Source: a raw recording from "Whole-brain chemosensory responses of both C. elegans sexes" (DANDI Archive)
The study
The authors hold adult C. elegans hermaphrodites and males in a U-shaped microfluidic trap, so that head and tail share one field, and flow food, pheromone, odour, salt, osmotic and toxic cues past the nose in random order (15 s each, then 45 s of buffer). They ask how chemosensory responses across the brain compare between the sexes.

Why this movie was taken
It is one recording of many in that collection and was not chosen for what it shows. An adult male (NeuroPAL strain, GCaMP6s in all neuronal nuclei) receives isoamyl alcohol 1:100, a strong odour, from 15.0 to 30.1 s (about frames 40 to 80), its first presentation in the recording; buffer flows before and after. Left panel: whole field, head on the right with nose up, tail on the left, mid-body out of view; green is GCaMP6s (brighter means more calcium), magenta a calcium-insensitive red nuclear marker; 0.4 µm per pixel. Small specks along the body can be gut autofluorescence. Right panel: the same head enlarged 2x, GCaMP6s alone in gray. There are 160 frames over 59.77 s, about 0.38 s apart. Each is a maximum projection of 23 smoothed planes, so depth is lost and nuclei can overlap. Contrast is fixed; motion and bleaching are uncorrected; the picture may be rotated or mirrored.

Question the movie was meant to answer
Does GCaMP6s signal in head or tail neurons change around odour delivery or removal, and if so, where, when and in which direction?

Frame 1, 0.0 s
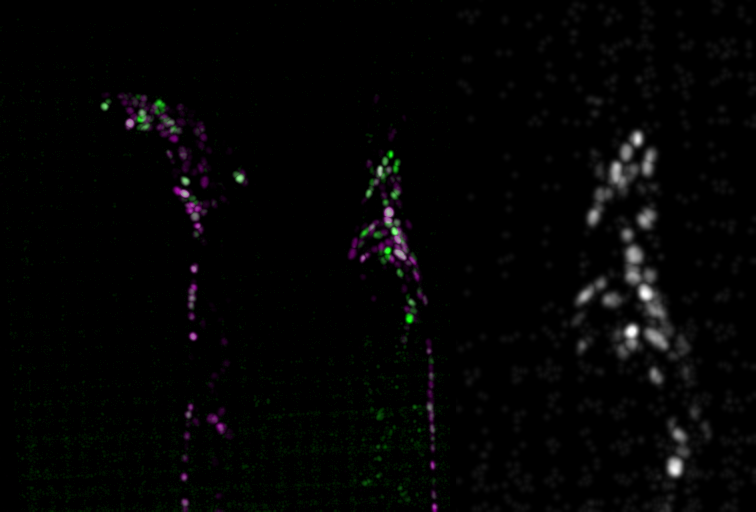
This is the nervous system of an adult male *C. elegans*, its head and tail folded into one view. In the head, sensory, inter- and motor neurons cluster in ganglia around the nerve ring, with sensory endings reaching to the nose. A row of ventral cord motor neurons runs back toward the tail, where a dense group of nuclei includes the male-specific neurons for mating. GCaMP6s reports calcium in each nucleus, a slightly delayed proxy for activity.

Isoamyl alcohol is detected at the nose by ciliated neurons. In patch-clamp work, 1% isoamyl alcohol, matching this 1:100 dose, depolarises AWA and ASH, whereas AWC and AWB are inhibited and then rebound on removal [PMC8600271]. Both ON and OFF responses are therefore expected, and tail neurons could respond only indirectly, through interneurons or changes in motor state.

At present the worm is in buffer, 15 s before odour. Its neurons already differ: one nucleus among the head ganglia and another behind them are especially bright in the GCaMP6s channel, several toward the nose and in the tail are GCaMP-rich, and most cord nuclei are dominated by the nuclear marker, as are parts of the ganglia. A single frame cannot separate high calcium from high expression, so this is the baseline against which changes must be judged.

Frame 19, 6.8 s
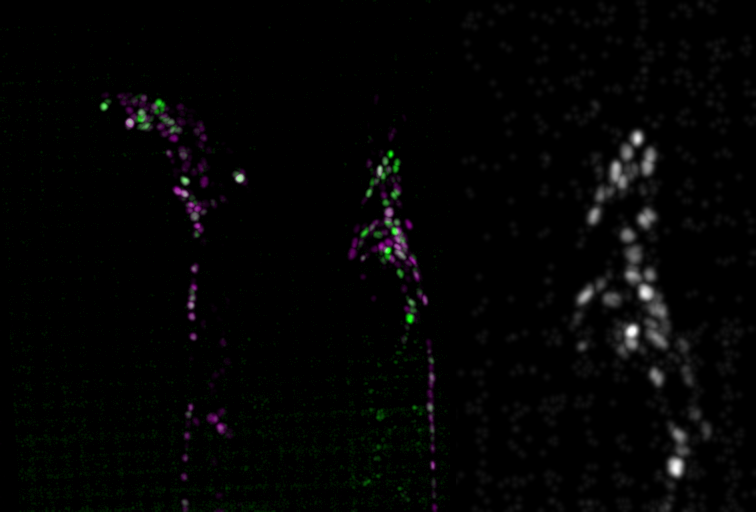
Still in buffer, the male's nervous system is already changing state. A large midline nucleus just ahead of the main ganglia loses nearly half of its GCaMP6s signal by 6 to 7 s, and an elongated nucleus on the ventral side of the ganglia loses about a third. A nucleus at the rear dorsal margin fades too. The brightest head nuclei, the one behind the ganglia and the GCaMP-rich tail nuclei barely change.

The nuclear marker, which should ignore calcium, changes as well, and in opposite directions in different cells. It falls in the elongated and dorsal nuclei and in several cord nuclei, while a few other cord neurons near both head and tail brighten, some about twofold. These cord nuclei scarcely move and their neighbours stay constant, so bleaching or displacement cannot explain the pattern.

The simplest reading is that the marker channel carries a calcium signal here. Opposed groups of cord motor neurons would then be switching together, as in the spontaneous motor-command states seen in other immobilised worms. An after-effect of an earlier cue is also possible, since this clip is cut from a longer recording.

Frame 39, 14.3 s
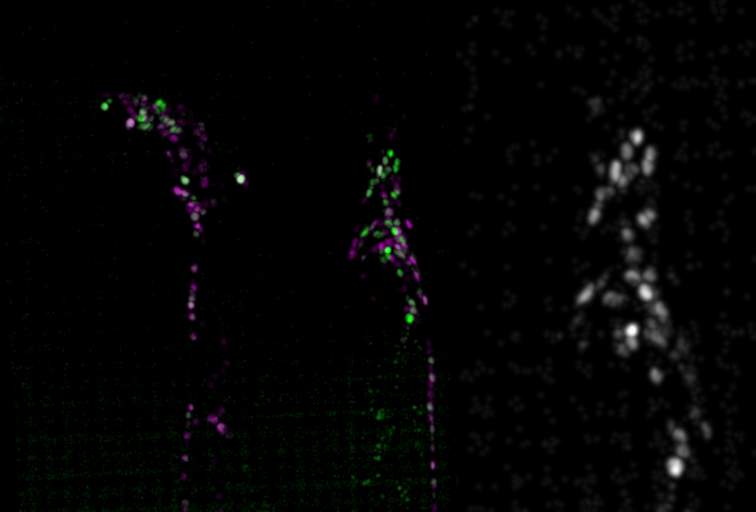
Just before the odour, the brightest GCaMP6s nuclei in head and tail are almost unchanged, but the activity shift continues in other cells. The midline nucleus ahead of the main ganglia and the elongated ventral nucleus dim further, in both GCaMP6s and the nuclear marker. The cord motor neurons that brightened earlier level off at about 11 s, while others go on fading smoothly. A nucleus on the ventral edge near the front of the ganglia and one just ahead of the bright nucleus behind them brighten in the marker channel.

The head lies still through this interval, with its nuclei drifting less than about 0.1 µm, so these opposite, cell-by-cell changes fit slow network activity better than movement or bleaching. They also mean that several neurons enter the odour pulse on a moving baseline.

A faint GCaMP6s patch close to the nose, on the side away from the ventral cord, flickers near background. It has little matching nuclear marker and may not be a neuron.

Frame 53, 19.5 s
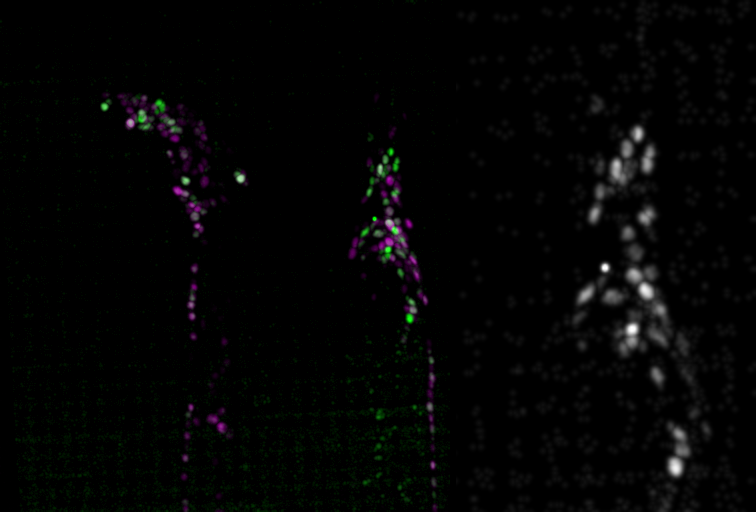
The male's head neurons respond promptly to isoamyl alcohol. Between about 16.2 and 16.5 s, just over a second after the scheduled switch, a few nuclei begin a steep rise in the nuclear-marker channel and reach half-maximum by 17 to 18 s: a midline nucleus at the front edge of the ganglia, two among the group toward the nose, and a soft dorsal nucleus at the front of the ganglia. The one just ahead of the brightest ganglion nucleus climbs over the same seconds from a higher baseline. The front midline nucleus reaches the display limit, and the strongest nose-ward one rises more than tenfold. GCaMP6s rises at some of these sites but much less, and the brightest GCaMP6s nuclei stay flat.

A calcium-insensitive protein should not switch on cell by cell with an odour. The two channels are probably exchanged in this rendering, making the changing channel the calcium report; the size of the change makes leakage from one into the other less likely. Prompt ON activity fits AWA or ASH and their partners, though no cell is identified. Tail ganglia show no matching rise, but several cord motor neurons dip between about 17 and 20 s. The front of the head also starts to slide noseward, by about 0.4 µm.

An intense spot in the GCaMP6s channel at the front of the ganglia appears only at 19.5 s, without marker signal, so it is probably a detector event.

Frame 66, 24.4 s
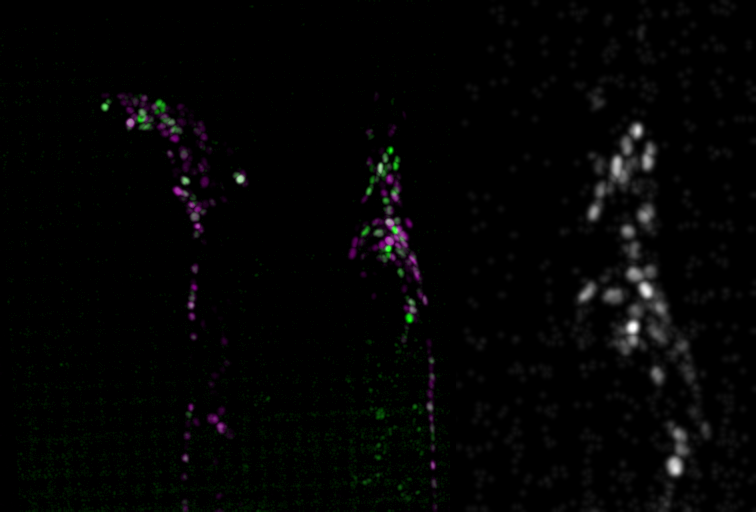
About 9 s into the odour pulse, the ON response is sustained. The front midline nucleus, the two responders toward the nose and the nucleus just ahead of the brightest ganglion nucleus stay high in the nuclear-marker channel, so these neurons are still driven rather than adapting quickly. The last of these also becomes visible with GCaMP6s, from near zero to a weak but clear signal that follows the same rise, which makes a mere tissue shift unlikely.

A second, slower group now joins. Nuclei beside and behind the bright ventral nucleus began to climb at about 19.5 s and the steepest is still rising, roughly tripled. Such a delayed ramp fits interneurons or head motor neurons integrating sensory input, although a spontaneous change of state could coincide. Meanwhile a ventral-edge nucleus and a cord motor neuron behind the head decline, and the midline nucleus ahead of the ganglia keeps fading.

The nose-ward nuclei have moved about 0.9 µm forward and the ganglia about half as far, while the bright nucleus behind them stays almost still, so the head is stretching. The tail ganglia keep their levels. The intense spot of 19.5 s lasted a single time point, too brief for GCaMP6s decay.

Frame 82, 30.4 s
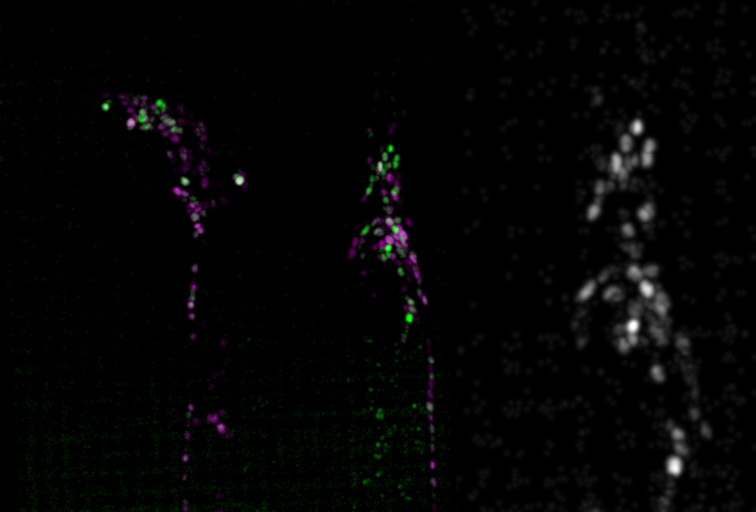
The slow group reaches its peak as the odour pulse ends. Nuclei beside and behind the bright ventral nucleus rise until about 29 to 30 s in the nuclear-marker channel, the steepest passing half-maximum at about 24 s, and weak GCaMP6s signals strengthen at the same place from about 25 s. The rise therefore began only 4 to 5 s after odour onset and built through the pulse. It probably reflects network recruitment behind the fast sensory ON response, though spontaneous activity cannot be excluded from one presentation.

The fast ON neurons remain elevated, with only slight decline in the strongest one toward the nose. A ventral-edge nucleus near the front of the ganglia keeps falling and is now at under half its pre-odour level, so some head neurons go down while others go up. The faint dorsal-margin nuclei show no lasting change.

The head has stretched steadily throughout the pulse: the nose-ward nuclei now lie about 1.4 µm and the ganglia about 0.8 µm farther noseward, while the tail has hardly moved. Muscle relaxation or a flow effect of the stimulus could cause this. The tail ganglia show no clear response. OFF activity cannot yet be judged, only 0.3 s after the switch.

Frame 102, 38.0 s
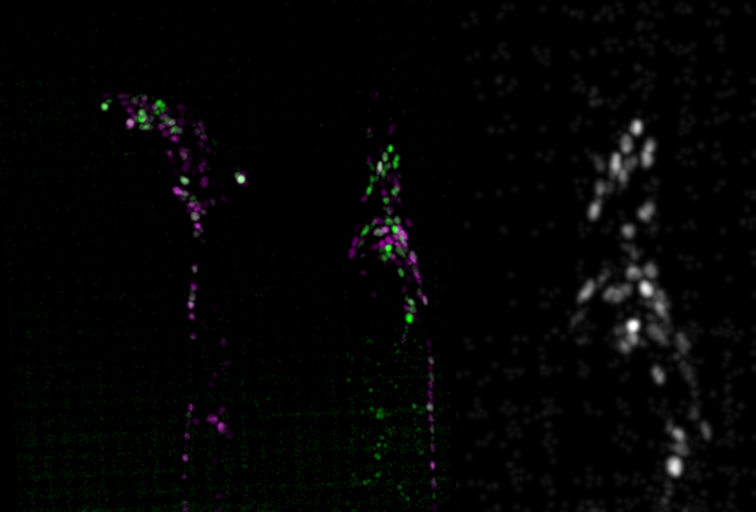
Removal of the odour produces a clear OFF response. At the front of the ganglia, beside the soft dorsal nucleus that responded to odour onset, a previously dim neuron switches on from about 31.6 s, passes half-maximum at 32.3 s and is near its plateau by 34 s, an eightfold rise in the nuclear-marker channel. GCaMP6s rises from near zero at the same spot, and this creates the second lobe of the patch. Movement cannot explain it, because the head has stopped sliding by about 31 s. The soft nucleus itself gains a second, smaller step.

The timing fits AWC, whose calcium in other work rises within 1 s of removal and peaks within 10 s [PMC3426523]. AWB, inhibited by 1% isoamyl alcohol and excited on its removal [PMC8600271], would fit as well, and the cell is not identified.

The fast ON neurons turn off in parallel. The front midline nucleus and the two nose-ward responders start to fall at about 31 s, are half down by 33 to 33.5 s and are close to baseline by 38 s. The one just ahead of the brightest ganglion nucleus holds until about 35 s, and the slow ramp group stays high. The head remains stretched. The tail ganglia and most cord neurons do not change.

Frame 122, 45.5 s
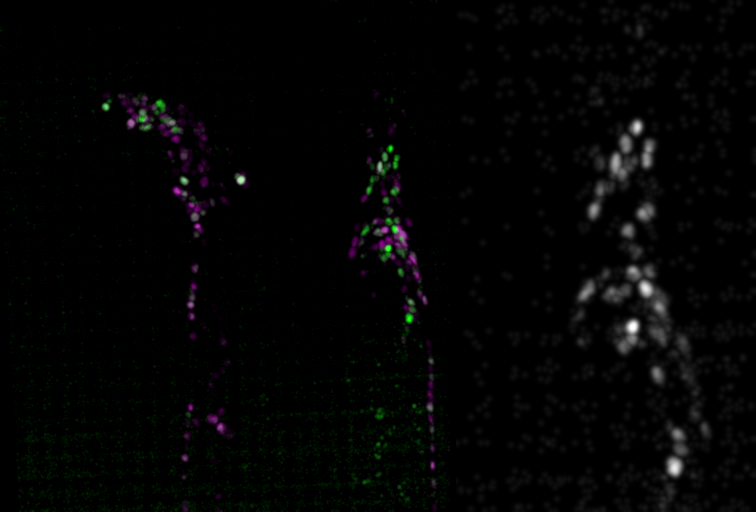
About 15 s after the return to buffer, the male's OFF neuron is still fully active. Its signal in the nuclear-marker channel stays on a plateau, and its weaker GCaMP6s signal declines only slightly, so the two-lobed patch at the front of the ganglia persists. A sustained rise of this length is compatible with an AWC-like rebound, which in other work returns to baseline over tens of seconds [PMC3426523], but does not identify the cell.

The soft nucleus beside it declines from its second step. The fast ON neurons have returned to their pre-odour levels or lower, and the nucleus just ahead of the brightest ganglion nucleus, slower to switch off, reaches its pre-odour level by about 42 s. The slow ramp group beside the bright ventral nucleus decays only gradually. The circuit thus separates into cells that follow the odour closely, one that marks its removal, and others that outlast both.

No consistent divergence appears between the small nuclei ahead of and behind the bright ventral nucleus in GCaMP6s. The brightest head nuclei and the tail ganglia remain steady, giving no sign of delayed recruitment of male tail circuits, and the head keeps its stretched position.

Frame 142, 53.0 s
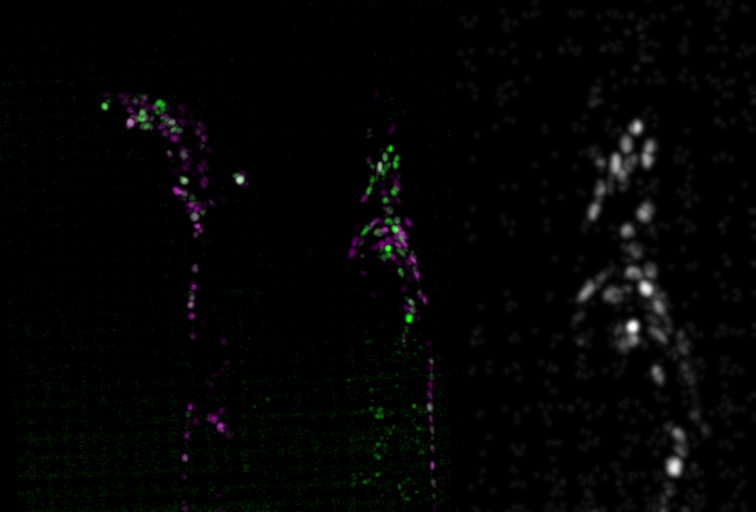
About 23 s after the switch to buffer, the OFF response begins to decay. The ventral lobe of the patch at the front of the ganglia starts to fall at about 47 to 49 s and has lost roughly a fifth of its nuclear-marker signal by 53.0 s, with GCaMP6s weakening in parallel. The patch therefore looks more like a single rounded nucleus. Because the head is now still, a genuine fall in activity explains this better than nuclei sliding back together. A slow return over tens of seconds fits the AWC time course known from other work, without proving identity.

Other head neurons change with no switch in flow. A nucleus on the dorsal margin, ahead of the elongated dorsal one, rises between about 46 and 53 s in both channels, and the ventral-edge nucleus that sank during the odour doubles again. These late, unprompted rises probably reflect spontaneous network activity. The slow ramp group keeps declining.

The dim nucleus immediately behind the brightest one continues only its slow fade through the movie. The brightest head nuclei, the tail ganglia and most cord motor neurons hold their levels.

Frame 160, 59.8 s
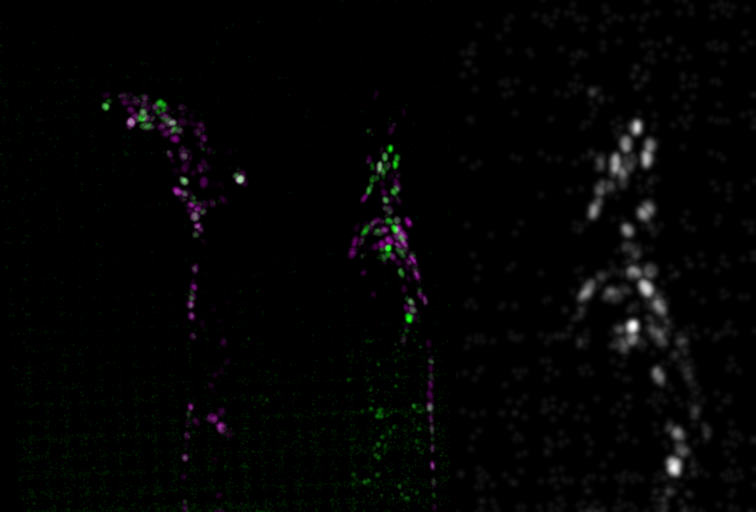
The male ends the record, almost 30 s after the return to buffer, with its odour-evoked activity mostly gone. The OFF neuron at the front of the ganglia has fallen to little more than half of its plateau, and its faint GCaMP6s signal is still shrinking. The slow ramp group continues to decay, and the fast ON neurons toward the nose and at the front midline stay low.

Spontaneous activity takes over elsewhere. The nucleus just ahead of the brightest ganglion nucleus brightens again between about 53 and 56 s with no change of flow, so its activity is not driven by odour alone. The ventral-edge nucleus climbs back almost to its pre-odour level. The tail ganglia and the brightest GCaMP6s nuclei stay steady.

Overall, this first presentation evokes a prompt, sustained ON response in a few head neurons, a slower ramp in others and an OFF response in at least one, with no matching tail response. All are strongest in the channel described as a calcium-insensitive marker, which behaves like the calcium sensor. Naming the cells would need NeuroPAL identities, and repeated presentations would separate odour coding from spontaneous state changes.

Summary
In this male, isoamyl alcohol drives a small set of head neurons. At this 1% dose, other work predicts excitation of AWA and ASH and inhibition then rebound of AWC and AWB [PMC8600271].

In buffer (0 to 15 s), a midline nucleus ahead of the ganglia and an elongated ventral one dimmed steadily, while some cord motor neurons brightened and others faded, probably a spontaneous motor-state change or an after-effect of an earlier cue. Just over a second after odour arrived (15.0 s), a front midline nucleus, two nose-ward nuclei and a soft dorsal nucleus rose steeply, while one ahead of the brightest ganglion nucleus climbed more gradually; most stayed high for the pulse. Nuclei beside the bright ventral one ramped up from 19.5 to 30 s. After removal (30.1 s), one frontal neuron switched on at about 31.6 s, held until about 48 s, then decayed, while most fast ON neurons fell to baseline by about 40 s.

These changes are largest in the channel described as a calcium-insensitive nuclear marker and appear only weakly, if at all, as GCaMP6s. An inert marker should not do this, so the channels are probably exchanged.

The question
Yes, in the head, if the changing channel is read as calcium. ON, increases: half-maximal at about 17 to 18 s, back down by half at about 33 s in the fastest cells. Slow increase: half-maximal at about 24 s beside the bright ventral nucleus. OFF, increase: one frontal nucleus, half-maximal at 32.3 s, about eightfold; the soft nucleus next to it takes a second, smaller step. Decrease: a ventral-edge nucleus fell through the pulse. Judged by the GCaMP6s label alone, only faint parallel rises are seen (ahead of the brightest nucleus, the ramp, the OFF lobe). Tail ganglia show no clear response; several cord neurons dip at about 17 to 20 s, possibly a motor effect. Cells are not identified, and one presentation cannot exclude weak responses.

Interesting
1. The nominally calcium-insensitive marker switches on and off cell by cell with the stimulus, and carries most of the large, smooth changes in the other recordings examined: two other males given this odour, a hermaphrodite given copper and a male given food. Exchange of the two channels is likely (high confidence that the signal is not inert, moderate for the cause). Checking the channel order in the raw file would settle it.

2. The head stretches noseward almost exactly during the pulse: nose-ward nuclei move about 1.4 µm and the ganglia 0.8 µm between about 16 and 31 s, then hold, while the bright nucleus behind them and the tail hardly move. Two other males given this odour stretch by about 0.3 and 0.8 µm from onset and relax after removal; the copper and food recordings show no such locked shift. The timing is firm; muscle relaxation, a solvent effect or flow could cause it. Buffer-to-buffer switches would test this.

3. The OFF neuron rises within about 2 s of removal and starts to decay some 17 s later, close to AWC in other work [PMC3426523], though AWB would also fit at this concentration. Confidence in the response is high, in its identity low. NeuroPAL identities would decide.

